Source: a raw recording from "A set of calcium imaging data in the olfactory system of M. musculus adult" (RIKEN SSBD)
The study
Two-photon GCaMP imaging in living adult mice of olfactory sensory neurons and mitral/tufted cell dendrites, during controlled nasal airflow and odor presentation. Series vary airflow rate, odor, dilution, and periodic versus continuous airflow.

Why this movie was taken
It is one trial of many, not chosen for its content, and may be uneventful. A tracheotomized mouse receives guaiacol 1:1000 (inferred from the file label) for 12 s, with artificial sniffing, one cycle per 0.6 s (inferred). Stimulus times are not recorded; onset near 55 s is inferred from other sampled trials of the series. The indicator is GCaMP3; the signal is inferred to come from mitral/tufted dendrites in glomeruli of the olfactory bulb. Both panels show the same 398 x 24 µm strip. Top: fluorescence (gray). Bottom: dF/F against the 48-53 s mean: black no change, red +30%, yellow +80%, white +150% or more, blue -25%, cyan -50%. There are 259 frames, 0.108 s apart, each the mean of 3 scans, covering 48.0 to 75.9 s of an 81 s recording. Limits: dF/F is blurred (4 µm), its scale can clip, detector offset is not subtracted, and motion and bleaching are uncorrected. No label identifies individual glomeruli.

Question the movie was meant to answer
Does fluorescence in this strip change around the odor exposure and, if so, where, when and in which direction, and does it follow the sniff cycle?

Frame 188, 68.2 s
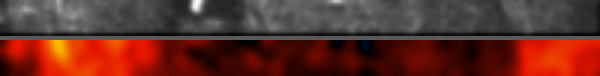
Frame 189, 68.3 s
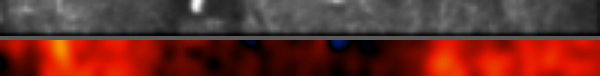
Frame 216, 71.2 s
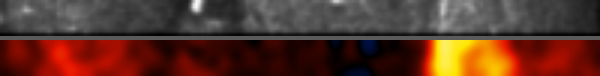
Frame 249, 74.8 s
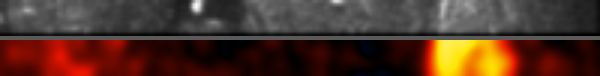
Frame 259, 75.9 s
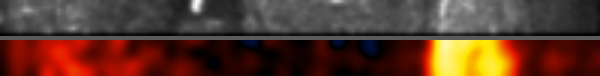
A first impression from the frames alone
A nearly silenced glomerulus responds again after the inferred odor end and is still pulsing when the movie stops. Seen: the narrow tufts fade to roughly 5-15% by 68.2 s, jump to 25-45% at 68.3 s, then reach crests of about 105-115% that continue to 75.9 s. The pulses keep the inferred 0.6 s sniff period, and most neighbors are falling or at rest. Known: off-responses and after-activity occur in the bulb, and strong odor can adapt receptor neurons or push them into depolarization block. Inference: this may be the most sensitive receptor for guaiacol, silenced at high concentration and released as the odor clears. Relief of presynaptic inhibition, recovered airflow drive or a contaminant wash-out could look the same. The sustained, sniff-locked form is less expected of a brief rebound burst.

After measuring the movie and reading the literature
Odor-silenced glomerulus switches back on after odor ends
In one mouse given a strong smell for about 12 seconds, one small patch of the smell-processing brain area responded, fell nearly silent while the smell was still on, and about a second and a half after the smell appeared to end began pulsing again with every artificial sniff until the movie stopped.

Not testable here: repeats, concentration, axonal input, flow off. This is one trial, and one of three responding territories.

Each glomerulus collects the axons of one receptor type and passes the signal to mitral and tufted cells. When guaiacol arrives near 55 s, the large territory at the left (A) and a narrow one (B) both respond strongly. A keeps pulsing with each artificial sniff until 66.7 s and then collapses, as expected for a 12 s odor. B fades with a time constant near 4 s and averages 19% at 64-67 s, while A is still near 128%.

The first reader's observation holds. B falls to 7.7% at 68.2 s, steps to 30% in one frame (about 12 baseline SDs) and climbs to crests of 117-120% that last to the final frame. Five of five bins in B step up at that frame; 25 of 25 outside step down. Thirteen of thirteen crests follow the 0.60 s period, with no late decline, in the same tufts as the first response (r=0.97). Motion, duplicates and clipping do not explain it, and averaging or blur could not create such a step.

The cause is open. After offset, 7 of 7 bins in A show small sniff-locked pulses that were absent before, which suggests odor lingers. B's pulses are 13 times its pre-odor modulation. The simplest reading is that full concentration suppressed B and falling concentration excites it again. Three results count against certainty. Sniff phase cannot separate odor drive from airflow drive, because it shifts with the assumed clock and B's faint pre-odor pulses may be spill from D. D's airflow pulses almost vanish after odor, so airflow or D's sensitivity may have changed. And B's crests do not fall as vanishing odor predicts. Receptor-neuron block, glomerular inhibition, airflow drive and a valve or contaminant event remain possible. That B has the most sensitive guaiacol receptor is a guess.

The nearest paper opened reports OFF responses in 2% of responding glomerular regions (PMC3578271). Sensitive mitral/tufted glomeruli can respond less at high concentration (PMC11908152), and their input adapts more and loses inhalation coupling (PMC8059884). What I did not find in the passages read is one glomerulus silenced under continuing odor and then restarted in sustained, sniff-locked form. The likely source paper was not found and Lecoq 2009 was not open, so it may already be plotted. Axon imaging and a dilution series, with a measured odor trace, would decide.

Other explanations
1. Relief of inhibition (GABA-B or lateral from A) with residual odor as drive: about 30%, counted inside the 60%. For: restart follows A's fall; PMC11908152 models inhibition of sensitive glomeruli. Against: A falls with a 0.46 s constant but B waits about 1.6 s, and B fades over about 4 s while A is nearly flat. Slow inhibition fits.
2. Airflow (mechanosensory) drive released or boosted, no odor needed: about 15%. For: sniff lock, and phase no longer excludes it. Against: 13-fold larger than before odor, and D, the territory with clear pre-odor airflow pulses, loses them.
3. Second odor, line contaminant, or valve/flow event near 68.3 s: about 15%. For: no valve record; sustained crests without decline. Against: 25 of 25 bins outside B show no step up at that frame.
4. Intrinsic rebound or network after-discharge: about 8%. Against: growing, sniff-locked, over 7 s.
5. Motion, focus, bleaching, saturation, splice: about 2%. Against: shift at most 0.35 px and no duplicates, visible in near-unclipped gray.

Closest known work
Opened means passages around search words were read, not whole papers.
- Nearest: PMC3578271 (opened). Same: glomerular OFF signals, 2% of 91 responding regions; offset timing shown by varying duration. Differs: OFF cells are described as transient rises; no on-then-suppressed-then-sustained sniff-locked sequence in the passages read.
- PMC11908152 (opened). Same: mitral/tufted glomeruli, nearly half respond less at higher concentration, more so if sensitive. Differs: separate concentrations; drop stated not to be rapid adaptation; no restart in passages read.
- PMC8059884 (opened). Same: artificial inhalation; adaptation grows and inhalation coupling falls at high concentration. Differs: short odor, slow return rather than restart.
- PMC4585128 (opened): 30 s odor habituates glomeruli via receptor input. Differs: recovery takes minutes.
- PMC6397952 (opened): mitral/tufted cells preferring concentration decrements. Differs: spikes, concentration steps.
- PMC8474650 (opened): mitral/tufted adaptation; no restart in passages read.
- Not open, leads only: PMC6666444 (Lecoq 2009), PMC3098702, PMC2269541.
Left as new: the sequence in one glomerulus of strong response, near-silence under continuing odor, then 13 sniff-locked crests after offset.

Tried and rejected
- Sniff phase as proof against airflow drive: rejected by my own check, because it depends on the assumed clock and on spill from D.
- Motion or focus step, duplicate frames: none.
- Display clipping: effect present in near-unclipped gray.
- First color decoding gave a false 32% plateau; replaced.
- Spill from A or D into B: subtracting 30-60% of D leaves B's post-odor amplitude at 33.6-33.8.
- Field-wide event: 25 of 25 outside bins step down.
- PMC5890244, PMC3610170, PMC12236928, PMC9352350: nothing matching in passages found. PMC3610170 warns that sniff bursts can mimic offset responses; here the sniff period is regular.
- Raw-data handling: 0.108 s averages give 5.6 frames per sniff, so the rhythm is not aliased slow noise, though faster events are lost. The strip is a single plane, not a projection. The 4 µm blur cannot make a 55 µm territory. Averaging, blur and the fixed baseline cannot create the step. The excerpt hides 75.9-81 s, so the end of the activity is unknown.

